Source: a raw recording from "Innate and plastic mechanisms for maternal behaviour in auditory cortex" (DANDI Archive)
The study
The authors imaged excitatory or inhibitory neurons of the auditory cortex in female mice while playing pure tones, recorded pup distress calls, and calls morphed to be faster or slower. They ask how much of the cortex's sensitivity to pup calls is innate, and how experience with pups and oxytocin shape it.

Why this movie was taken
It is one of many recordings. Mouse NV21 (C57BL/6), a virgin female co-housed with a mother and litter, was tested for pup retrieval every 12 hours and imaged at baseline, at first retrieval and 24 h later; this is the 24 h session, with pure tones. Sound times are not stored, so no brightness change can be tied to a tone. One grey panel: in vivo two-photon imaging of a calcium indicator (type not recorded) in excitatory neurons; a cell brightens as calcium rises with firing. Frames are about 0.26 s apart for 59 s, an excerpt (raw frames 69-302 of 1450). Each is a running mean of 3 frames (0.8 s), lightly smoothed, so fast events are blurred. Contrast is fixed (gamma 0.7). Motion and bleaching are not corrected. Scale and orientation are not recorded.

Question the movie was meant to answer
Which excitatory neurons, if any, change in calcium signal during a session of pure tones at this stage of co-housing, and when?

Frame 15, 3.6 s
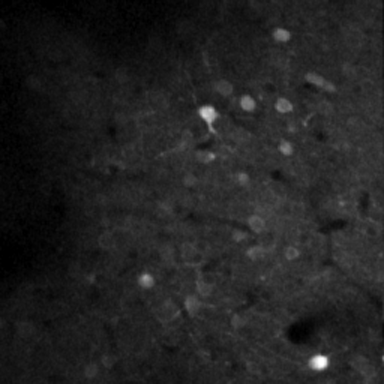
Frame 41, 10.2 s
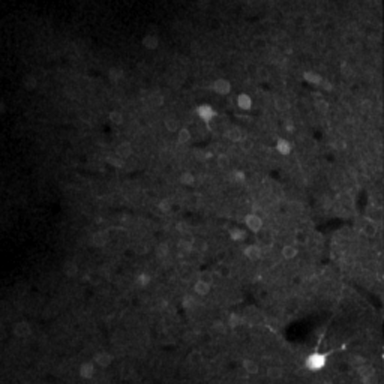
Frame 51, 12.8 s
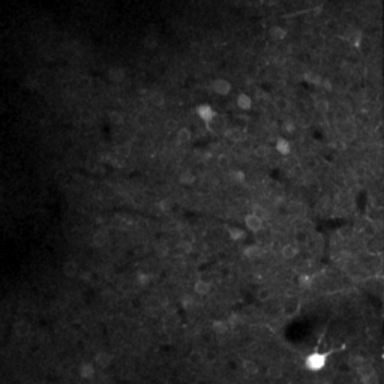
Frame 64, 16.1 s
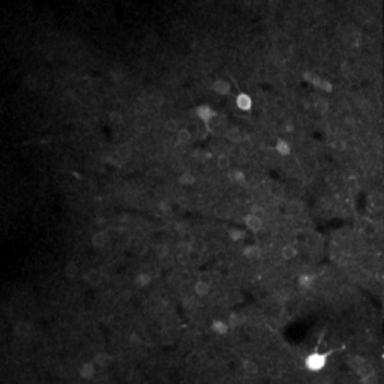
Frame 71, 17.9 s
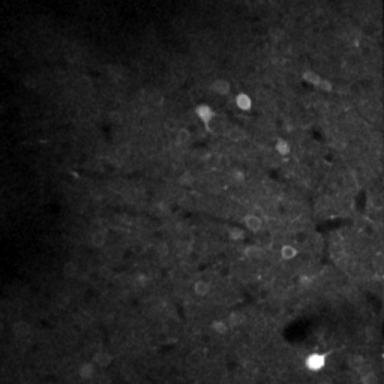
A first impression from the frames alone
Population events sit on a clock of about 5.1 s (20 frames), with skipped beats, for more of the movie than the summary allowed. The surge peaks in the notes (13.1, 18.2, 23.3, 28.4 s) fall at frames 52, 72, 92 and 112, which is 20 frames apart. The same grid, extended, predicts 38.7, 43.8, 48.9 and 54.0 s. The notes record a slight neuropil rise at 38.7 s, a neuropil peak near 44.2 s, a multi-cell burst at about 49.2 s, and the brightest neuron with other cells near 54 s. Backwards it predicts 2.8 s, when the small ring neuron, thick-process neuron and an upper-edge soma brighten. About 7.9 and 33.5 s have no clear surge. Adding the excerpt offset, the four main peaks are raw frames 120, 140, 160 and 180. My inference is that a regularly delivered sound, perhaps locked to frame number, drives or gates the events; skipped beats could be ineffective tones or a different brain state. A slow intrinsic rhythm could look similar, and I chose the grid after seeing the peaks. The 0.8 s averaging limits timing.

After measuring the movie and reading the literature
Hidden tone schedule probably recovered from brain activity
In tone sessions from four mice, listening brain tissue brightened clearly at 25 of 45 ticks of a clock of 20 camera frames (about 5.1 s) counted from the start of each recording, against about 11 expected and 5 of 24 in two pup-call sessions, so these surges are probably ordinary responses to tones whose times were not stored.

The tests that would settle the cause, the tone log, a silent session and all 1450 frames, could not be run. What follows establishes timing and infers the cause.

Auditory cortex surges both when sounds arrive and spontaneously, so a movie without sound times is ambiguous. The first reader fitted a 20-frame clock after seeing the peaks. Those peaks are real: the three tallest rises, at raw frames 121, 141 and 161, are 18, 21 and 29%. Local onsets gather in two of twenty phases, 112 against 40 expected. But only 6 of 11 beats show a clear rise, three show no population rise, one is mainly two cells, and other surges fall off the clock. A period-corrected test on this movie alone was uninformative, since it missed its own positive control.

The claim rests on other mice. Their excerpts begin at different raw frames, so a frame-locked sound predicts one raw phase and different movie phases. With period and phase fixed from the main movie, each of three other tone movies agrees (p 0.018, 0.04, 0.018). Jointly this setting ranks first of 430, p at most 0.0006 with four neuropil measures; p is 0.001-0.004 with any one movie left out, and 0.044 if the prediction is ignored and the whole search corrected for. Over all four, 25 of 45 beats rise clearly against about 11 expected. Two pup-call movies give 5 of 24, and injected rises like those of the tone movies would usually have been found there.

Several measurements go the other way. Counting rising blocks instead of neuropil gives only p 0.05 jointly and fails in one movie. Peak regularity is not significant in two of the three replicates. Average rises there are only 2-3%. The darkest pixels rise at beats too, probably haze. The exact period may differ slightly from 20.

Averaging and excerpting did not make the clock: noise put through the same running means gave the nominal 5% of false positives, and keyframes cannot give different movie phases. Motion is no larger at beats in the main movie, untested by phase elsewhere. A free intrinsic rhythm does not predict a phase shared by four mice.

I therefore hold, at about 0.9, that a sound event came every 20 frames in these four recordings. That it is the tone and not a click tied to it, and why about half the beats are weak, is untested. Known work already shows sounds evoking population events on about half of presentations (PMC9534770). The biology is ordinary; what is left is a useful inferred schedule for recordings archived without one. The source paper could not be read and may print the interval.

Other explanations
Intrinsic rhythm near 0.2 Hz: fits one animal; does not predict a shared raw-frame phase in four mice. About 3%.
Chance: main alone cannot exclude it; preset replication p <= 0.0006, search-corrected 0.044. About 3%.
Instrument or brightness artefact: the darkest pixels also rise at beats in all four tone movies, by 11% in other5 against 2% in bright pixels. Haze is likely, but a small electrical or light pick-up tied to the trial is not fully excluded. Against it: structured maps, local cell onsets, and beats without any rise. About 2-3%.
Excerpting, averaging, codec: noise put through the same running means gave 5% false positives at the 5% level. Movie-frame phases differ (12, 17, 8, 18), so keyframes are excluded. Under 1%.
Motion or startle: main-movie steps are not larger at beats (0.15 against 0.19 px); not tested by phase in the other movies, of which other3 moves most (0.37 px per frame). About 2%.
A click or other cue tied to the tone cannot be separated from the tone; counted within sound locking.
Spontaneous events probably explain the off-clock surges and coexist.

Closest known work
Nearest: PMC9534770 (opened). Two-photon imaging of mouse auditory cortex; sounds evoke population events on 52 +/- 20% of presentations with large disparity between sounds, alongside ongoing events at about 0.42 Hz. Same: partial evoking and coexisting ongoing events. Differs: sound times known, 30 Hz, deconvolved cells. Left as new: only the inferred interval and phase for these four dandiset recordings; the biology is not new.
PMC7331716 (opened): half-octave tones, 4-6 s interval, mouse A1; neuropil subtracted, no maternal experience.
PMC9347310 (opened): pure tones at 3 frames/s in layer 2/3 excitatory neurons, interval 1.5 s, timing known.
PMC8387235 and PMC13321355, opened: pup-call learning, no comparable two-photon tone interval in passages read.
No paper in ten searches recovers tone timing for this dandiset.

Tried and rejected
Block-shuffled period test gave p = 1.0 for every movie: invalid, discarded. Interval-shuffle test with period search failed its positive control. Rising-block measure weak or negative in the other tone movies. Spatial pattern repeats between beats are weak outside the main movie. A 30-frame period in the call movies was best of its search but is not significant (search-corrected p 0.86) and is dropped. Reading 1450 as 72 x 20 + 10 is numerology and is dropped.

